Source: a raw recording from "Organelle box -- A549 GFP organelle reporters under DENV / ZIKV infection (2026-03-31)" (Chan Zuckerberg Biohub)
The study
Live A549 human lung adenocarcinoma cells, each well carrying one GFP-tagged organelle marker, were imaged in 3D every 6 h on a spinning-disk confocal under four conditions: two uninfected replicate wells, Dengue virus and Zika virus. The collection allows organelles to be compared with and without infection.

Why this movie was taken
It is one field of uninfected control well A1, one of 18 uninfected fields with this marker (wells A1 and B1); nobody chose it for what it shows, and it may be uneventful. Left: GFP-tagged SEC61B, an endoplasmic reticulum marker, as the archive's maximum projection, which may not span the cells' whole depth. Right: label-free phase, one plane, reconstructed from brightfield. Both panels show the same field, at 0.352 µm per pixel. There are only 4 frames, at 0, 6, 12 and 18 h after the first frame, so cells can move, divide or detach unseen between them. Fluorescence is shown at gamma 0.7 with fixed contrast, and the brightest parts can saturate; bleaching, drift and focus were not corrected. Machine-predicted nucleus and membrane channels are not shown.

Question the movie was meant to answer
Without virus, what do the endoplasmic reticulum signal and the cells' shape, number and arrangement look like over 18 h, as a baseline for the infected wells?

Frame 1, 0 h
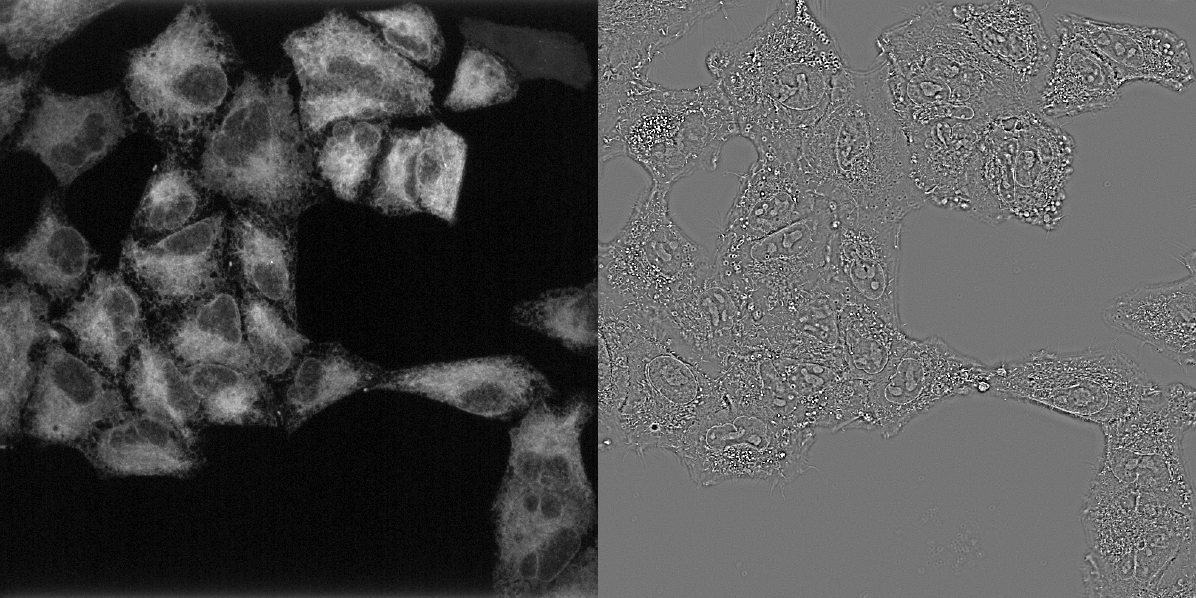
These A549 lung adenocarcinoma cells are in an uninfected, subconfluent state, spread on the substrate as cohesive islands with open space around them. SEC61B is a small, tail-anchored subunit of the translocon, the channel through which new secretory and membrane proteins enter the endoplasmic reticulum (ER), so its GFP tag outlines that membrane. The ER is continuous with the nuclear envelope, which explains the thin rims around the unlabelled nuclei. Signal is densest beside the nuclei, where ER is thick and probably rich in sheets, and opens into a lacy tubular network toward the cell edges. Dengue and Zika viruses are known to remodel ER membranes into replication sites, so this ordinary layout is the reference for the infected wells.

Phase shows flattened cells with nucleoli and abundant cytoplasmic granules, probably vesicles or lipid droplets; no clearly rounded mitotic cell stands out. Marker level differs between neighbours: a small cluster beside the gap is bright, probably reflecting uneven expression plus cell thickness. One cell near the upper edge is different in kind: its faint signal is even across nucleus and cytoplasm, with no nuclear rim or lacy network, so it probably carries little or no tagged SEC61B and glows from autofluorescence or free fluorescent protein. One cluster cell has two small, round, rimmed nuclear compartments, suggesting a binucleate or abnormally divided cell. Along the lower gap, a tapered cell meets its neighbour through a narrow contact, which could be migration or a late division link.

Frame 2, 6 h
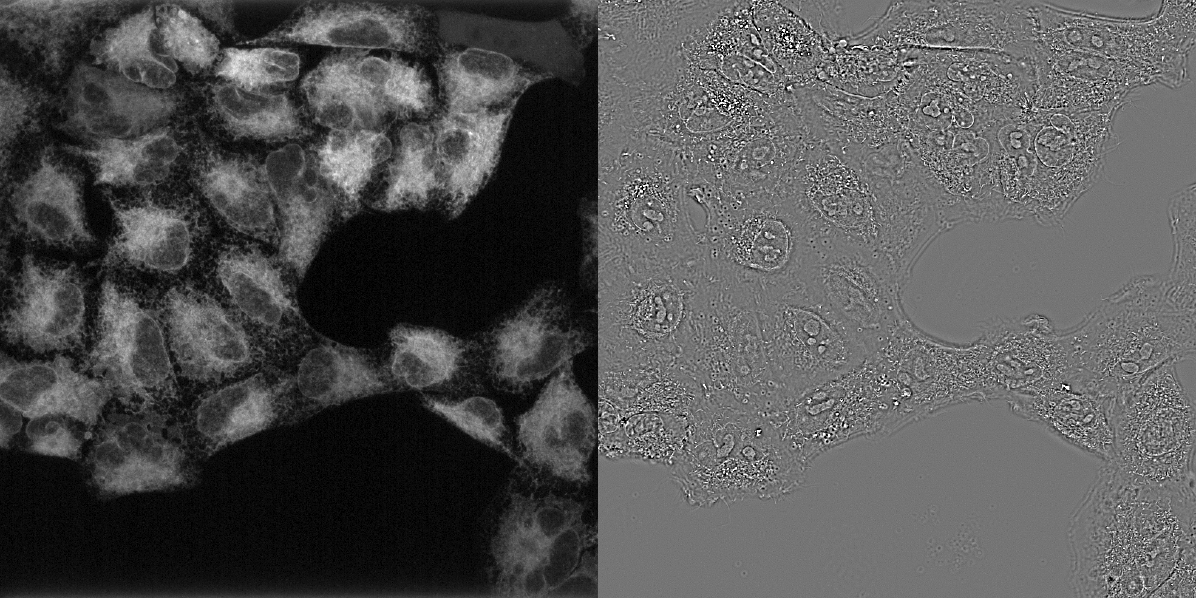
The cells are spreading and moving into open space, so the separate islands have become a more continuous sheet. Small gaps on the left side of the sheet have mostly filled, the upper gap has lost about 30% of its area, the bright cluster has broadened against its neighbours, and the narrow lower contact is now a multicellular bridge. The bridge shows migration and adhesion at work, but it does not reveal what the narrow contact was, because a late division link could also have been cut and overgrown within 6 h. The bridge borders the remaining gap with a smooth, concave edge, suggesting tension, probably from actomyosin, which is not labelled here.

As cells flatten, SEC61B shows dense ER beside the nuclei and more extensive lacy ER in the thin margins, a redistribution expected from spreading rather than evidence of stress. The dim upper cell keeps its faint, even signal, which spares only its nucleoli, so it still shows no ER pattern and is probably unlabelled. Several cells have lobed or multiple rimmed nuclear compartments, including one at the gap edge with small satellites resembling micronuclei, so such nuclei belong in the uninfected baseline.

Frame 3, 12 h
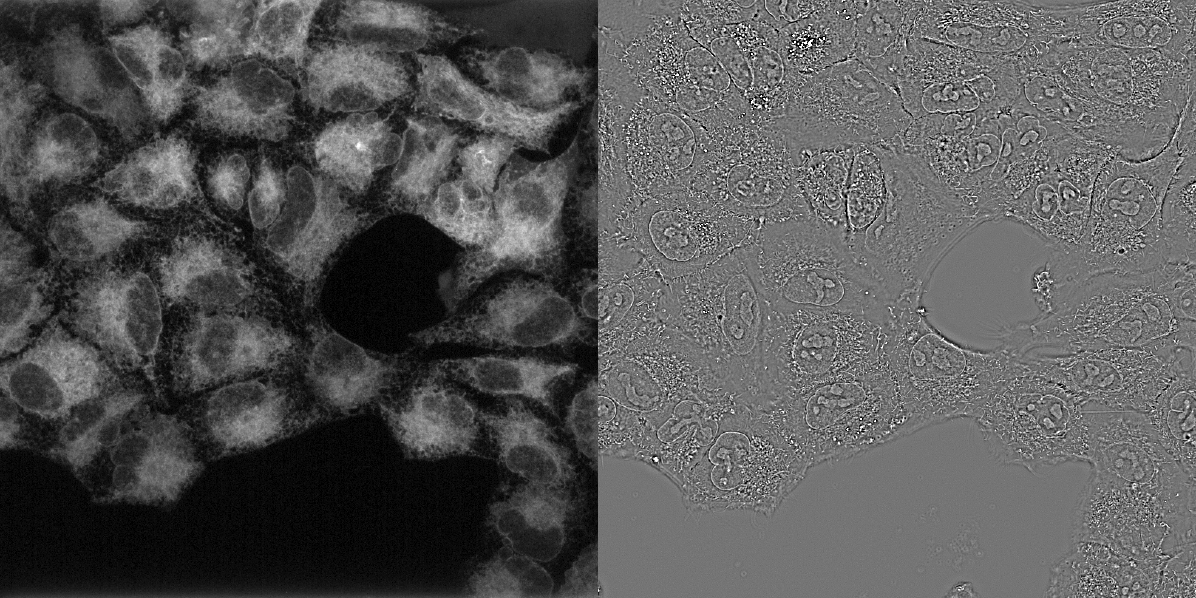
The cells have nearly closed the upper gap by advancing from its open side. Cells of the bright cluster and those rising from the lower bridge now meet, leaving a small, rounded hole, while the larger lower gap has changed much less. Lacy SEC61B-labelled ER extends into the margins bordering the hole, as expected if ER tubules follow spreading lamellae. The smooth, concave rim fits tension along the edge, though crawling probably did most of the closing.

Proliferation probably contributes: left of the hole, two small, granular cells with small nuclei lie side by side along a straight contact, where one granular cell sat at 6 h. They are probably daughters of an unseen division.

Some bright-cluster cells now have compact SEC61B knots or short branching strands beside the nucleus, and one has several rimmed nuclear compartments around a bright junction. These could be stacked ER or folded nuclear envelope. Because these cells are uninfected, such foci alone should not be read as viral remodelling.

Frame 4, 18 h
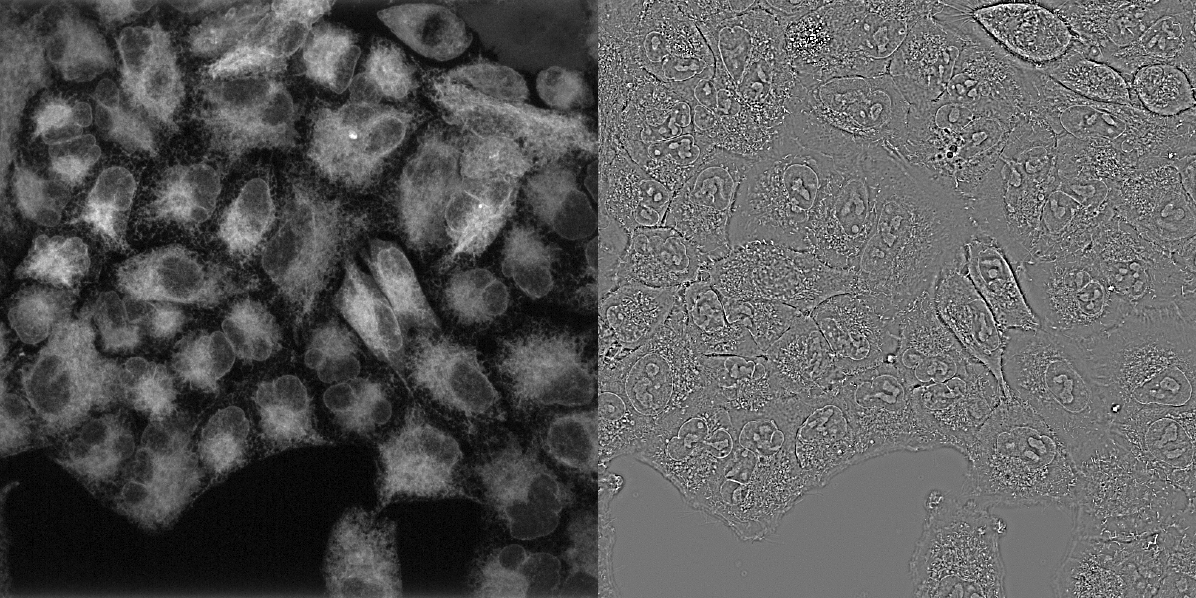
The cells have sealed the upper hole and become more crowded, so the baseline combines sheet closure with proliferation. One thick, lens-shaped cell near the upper edge is probably in mitosis: SEC61B fills its cytoplasm evenly but avoids an irregular zone with no nuclear rim, and phase shows no nucleoli, as expected once the nuclear envelope has broken down around condensed chromosomes. Two smaller thick cells beside it could be newly divided. Elsewhere, small cells whose nuclei face each other across a straight border are probably daughters.

Two elongated cells now lie side by side where the hole was. Their matched size suggests sisters from an unseen division, although neighbours migrating in from opposite sides would look similar. Their strong phase borders suggest thick, incompletely spread cells. Around them, smaller cells have compact ER beside the nucleus and lacy ER in thin margins; phase shows that the dim areas between them are mostly cytoplasm.

The lower gap persists but loses about 40% of its visible area, as the bridge pushes its edge forward and cells enter from below and from the side.

Lobed or multiple nuclear compartments are still common. The compact focus, about 2 µm wide, seen at 12 h in one bright-cluster cell probably persists, and a cluster mate has coarse SEC61B strands and a smaller focus, perhaps bundled or stacked ER. These uncommon, uninfected examples favour comparing frequency and size, rather than mere presence, with infected wells.

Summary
A549 cells in this uninfected field build up a sheet by spreading, crawling and dividing, while their ER keeps its basic plan: a nuclear envelope continuous with dense ER beside the nucleus and a lacy network toward the margins. At 0 h the cells form islands separated by open space and cover about 65% of the field. By 6 h they have filled the small gaps, and a narrow contact has become a multicellular bridge. By 12 h cells advancing from the open side have reduced the upper gap to a small hole with a smooth rim. By 18 h that hole is sealed, two thick, elongated cells lie where it was, and cells cover about 90% of the field. The larger lower gap persists but has lost about half its visible area. By eye, cells rise from about 30 to 36, 41 and then the mid-50s, including those cut by the edges. Side-by-side pairs at 12 and 18 h suggest division, and one cell at 18 h is probably in mitosis, but cells also entered the field. SEC61B-labelled ER extends into thin margins as cells spread and is more compact in small, crowded cells, so its layout follows cell shape.

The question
The movie answers the question partly. All four frames show the baseline ER pattern: rimmed nuclei, dense ER beside the nucleus, a lacy periphery and uneven brightness between neighbours. One cell shows no ER pattern at all and is probably unlabelled. Comparing 0 with 18 h shows more cells, average spread area smaller by roughly a quarter and a nearly continuous sheet, with no obvious widespread rounding or cell loss. Compact ER foci (12 and 18 h) and lobed or multiple nuclear compartments (all frames) occur without virus. One dengue and one Zika field with the same marker look different by 12 and 18 h: many cells there hold large, bright ER masses beside the nucleus, consistent with the known gathering of ER into flavivirus replication compartments (PMC10754076). Infected wells should therefore be compared at similar density and time. Six-hour gaps leave division, death and migration rates unresolved, the projection hides ER stacking in depth, uncorrected bleaching and focus limit intensity comparisons, and one field cannot show variation between wells.

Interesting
1. A few cells carry bright SEC61B knots, about 1 to 2 µm wide, or coarse strands beside the nucleus at 12 and 18 h; similar spots appear in other uninfected fields. They could be stacked or organized smooth ER, or folded nuclear envelope. Weak attraction between fluorescent tags on ER proteins, including Sec61, has been proposed to stack ER, but such stacks also occur in untransfected cells (PMC2737311). The tag's expression level here is not stated. Their presence is clear; their nature is uncertain. Correlative electron microscopy, the original z-stacks and antibody staining of untagged cells would test this.

2. Many cells have lobed nuclei or several rimmed compartments, some resembling micronuclei. Chromosome missegregation, failed cytokinesis or simple nuclear lobulation could explain them. I am fairly confident of the shapes but not the cause. A DNA and lamin stain, with imaging every few minutes through mitosis, would separate these.

3. The upper gap closes while the lower one lags until 12 h and then shrinks faster, although both have smooth, concave stretches of edge. Gap size, local crowding, cells arriving from outside the field, or a mix of crawling and actomyosin tension could set the difference. In MDCK sheets, concave edges favour purse-string movement and dense, sheet-like ER, convex edges crawling and ER tubules (PMC12527913); the lacy ER along this rim does not obviously fit the first pattern. Uneven closure is clear; the mechanism is a guess. Actin and myosin reporters, laser cutting of the edge, and Rac or myosin inhibitors on gaps of defined size would test it.

